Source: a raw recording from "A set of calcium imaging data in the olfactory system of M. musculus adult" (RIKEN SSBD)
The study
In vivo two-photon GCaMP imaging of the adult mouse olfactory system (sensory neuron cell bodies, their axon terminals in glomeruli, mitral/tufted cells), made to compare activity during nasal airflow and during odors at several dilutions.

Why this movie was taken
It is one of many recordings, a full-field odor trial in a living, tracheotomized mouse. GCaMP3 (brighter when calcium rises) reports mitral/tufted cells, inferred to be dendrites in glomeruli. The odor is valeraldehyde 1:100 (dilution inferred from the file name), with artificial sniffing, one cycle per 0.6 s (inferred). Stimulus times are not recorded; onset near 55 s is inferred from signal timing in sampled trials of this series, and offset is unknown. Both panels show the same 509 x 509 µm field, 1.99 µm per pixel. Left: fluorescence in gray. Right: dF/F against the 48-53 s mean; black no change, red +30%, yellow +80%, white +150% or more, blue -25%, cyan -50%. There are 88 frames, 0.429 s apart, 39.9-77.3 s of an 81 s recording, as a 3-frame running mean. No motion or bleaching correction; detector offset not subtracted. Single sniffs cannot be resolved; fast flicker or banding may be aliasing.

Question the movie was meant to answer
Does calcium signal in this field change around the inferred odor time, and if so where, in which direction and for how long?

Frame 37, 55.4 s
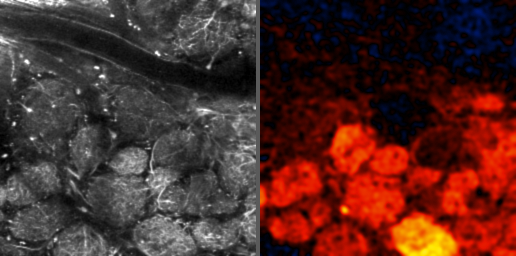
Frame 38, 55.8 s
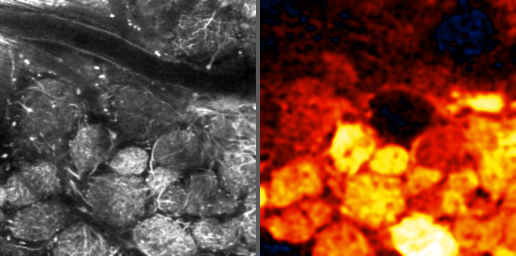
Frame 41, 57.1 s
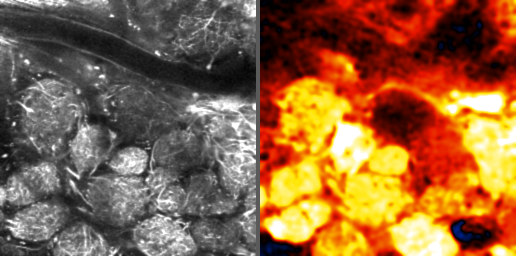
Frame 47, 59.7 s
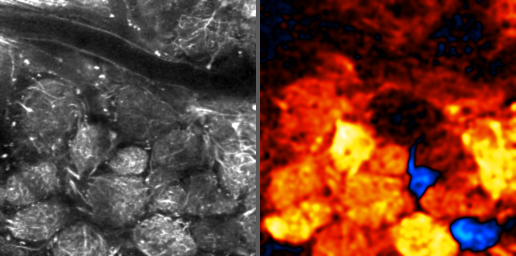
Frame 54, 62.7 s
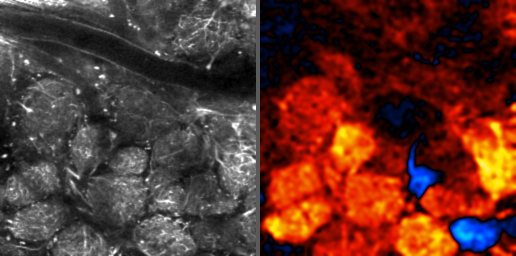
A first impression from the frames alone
About one second of excitation flips into suppression lasting 19 s or more, without rebound. Seen: both tufts rise with their neighbours at 55.4-56.7 s, collapse by about 57-58 s, and stay near -30% to 77.3 s. The coordinated drop near 67.4 s, probably odor offset, barely changes them. Established: mitral/tufted cells can show excitation followed by inhibition. The unusual part is the persistence for about 10 s after the apparent offset while nearby tufts drop, rebound or recover. Inference: inhibition may outlast the odor, ongoing activity may have been switched into a low state, or airflow-driven sensory input to these glomeruli may be lastingly depressed. The earlier notes report the same in two repeats.

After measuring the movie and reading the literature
Brief odor excitation, then lasting loss of sniff-rate signal
In three of three odor trials in one mouse, the same two glomerular tufts flared for about two seconds, then went dim and lost a calcium ripple at the inferred sniff rate until the movie ended, about 9 s after the odor apparently stopped, while some neighbouring tufts kept theirs.

What cannot be tested comes first: there is no odor-valve or sniff record, blank-air trial, other odor, second mouse or sensory-terminal recording of this field. Cause and circuit site are therefore open, and 'after odor' rests on a coordinated fall in fluorescence at 66.6-68.3 s.

Most tufts brighten when valeraldehyde arrives and fade slowly. Two behave differently in 3 of 3 trials. They rise with the others at 55.1-55.3 s, peak at 56.2 s (+59 to +75%), cross zero at 57.2-57.5 s and settle at -30 to -36%. They remain below -20% for 18.5-19.3 s, to the end. The first reader's observation is confirmed, except that excitation lasts about two seconds at this smoothing and the wedge tuft rises very slightly late.

The added result is a ripple. A 0.6 s sniff sampled every 0.43 s should alias to 0.66 Hz. Both tufts peak there before odor in 3 of 3 trials. The ripple then falls from 1.9-2.5% to 0.01-0.11%, while centre, bottom and right-edge neighbours retain it. The gray panel gives the same result. Of 69 ten-pixel blocks with ripple before odor, 31 lose it late, 16 keep it and 22 are intermediate. Fifteen lose it already during odor, all on these two tufts. The other lost blocks include a third tuft, which loses it only after offset, so the effect is not unique.

Could processing produce this? Drift is under 0.4 pixel, and resting brightness is similar across trials. The running mean blurs onset and cuts the ripple to about 19% of its true size, equally throughout, so cannot remove it selectively. ROIs were chosen for being dim, which selects depth but not rhythm. The excerpt ends at 77.3 s of 81 s, so recovery is unseen. Scatter remains possible in small changes.

Several results limit interpretation. Ripple loss and dimming correlate at 0.90 and no block lost ripple without dimming. Low sensitivity of the indicator at low calcium could contribute. The bottom neighbour responds earlier and more strongly, yet is not silenced. Thus loss of sensory drive (about 45%) is only modestly preferred to outlasting inhibition in the bulb (about 30%), continued odor or an intrinsic down state.

The nearest opened paper, PMC8059884, reports M/T suppression with reduced glutamate input. What remains as new is narrow: two tufts in one field losing the sniff-rate signal for about 9 s beyond apparent offset. The source text and a paper on odor afterimages could not be read and might already contain it.

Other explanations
1) Bulb inhibition (intraglomerular or lateral) outlasting odor: about 30%. For: delayed after excitation; excited neighbours; suppression of M/T glomeruli grows with excitation of others (PMC11908152). Against: population excitation is only about +5% after 68 s, yet A does not recover; the centre neighbour keeps its ripple.
2) Intrinsic M/T down state: about 10%. For: rat mitral cells have minute-long silent periods (PMC4254087). Against: bursts there were asynchronous and inhibitory odors seldom ended them; here whole tufts switch in 3 of 3 trials.
3) Odor still delivered, so the response never outlasts it: about 12%. Against: coordinated population drop at 66.6-68.3 s. Not excluded without a valve record.
4) Focus, motion, bleaching, scatter or display artefact as the whole effect: about 3%. Against: sharp borders, stable landmarks, similar resting brightness in three trials, agreement of both panels.
Separately: the ripple may be something other than sniffing, such as aliased pulsation: under 5%. Vessel and bright top-right tuft carry only 0.1-0.3%; maps fill glomeruli.

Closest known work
NEAREST, PMC8059884 (opened in passages): suppression of mouse M/T glomeruli usually with lower glutamate input; 3.5% of glomerulus-odor glutamate responses biphasic. Same: excitation and suppression at glomerular scale. Left as new: about 9 s persistence past apparent offset with loss of the sniff-rate ripple, in two tufts of one field.
PMC11908152 (opened in passages): M/T glomerular suppression grows with excitation elsewhere; passages read do not test persistence.
PMC13116878 (opened in passages): airflow-supported basal activity specific to glomeruli; no switch by a short odor in the passages read.
PMC4254087 (opened in passages): minute-long mitral silent periods in rats; one cell inhibited by 40 s of odor resumed promptly at offset.
PMC4585128 (opened in passages): minutes-long peripheral habituation, measured as reduced excitation.
PMC3578271 (opened in passages): inhibited juxtaglomerular cells. PMC7335155 (opened in passages): antagonism in sensory neurons. PMC3610170 (opened in passages): M/T dynamics awake and anesthetized.
Could not be opened: PMC3761593 on odor afterimages and PMC6762867 on mitral bistability; the first could reduce novelty.

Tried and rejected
Drift and copied trials. Bleaching: resting brightness similar in three trials; their order and intervals are not recorded. Scattered light as sole cause of the early rise: peak linear dF exceeds the adjacent gap 1.5-2.2 times, though some scatter remains. A and B as the earliest, most sensitive glomeruli: not supported; bottom neighbour is earlier in 3 of 3 trials. Ripple loss unique to A and B: not supported after offset; C goes from 1.7% before to 2.1-2.5% during and 0.2-0.6% after, with a dip to about -20% that begins to recover. Ripple loss as a color-coding effect: rejected, gray panel agrees. Ripple loss without depression was sought and not found: no lost block lies above -5% dF/F, so ripple and level are not independent evidence. The upper-field null is not zero (late maximum-over-trials 95th percentile 0.65% per block), so small residual ripple in single blocks cannot be excluded; whole-tuft averages are cleaner. First-frame dimming in movie 4 did not repeat in the same way.

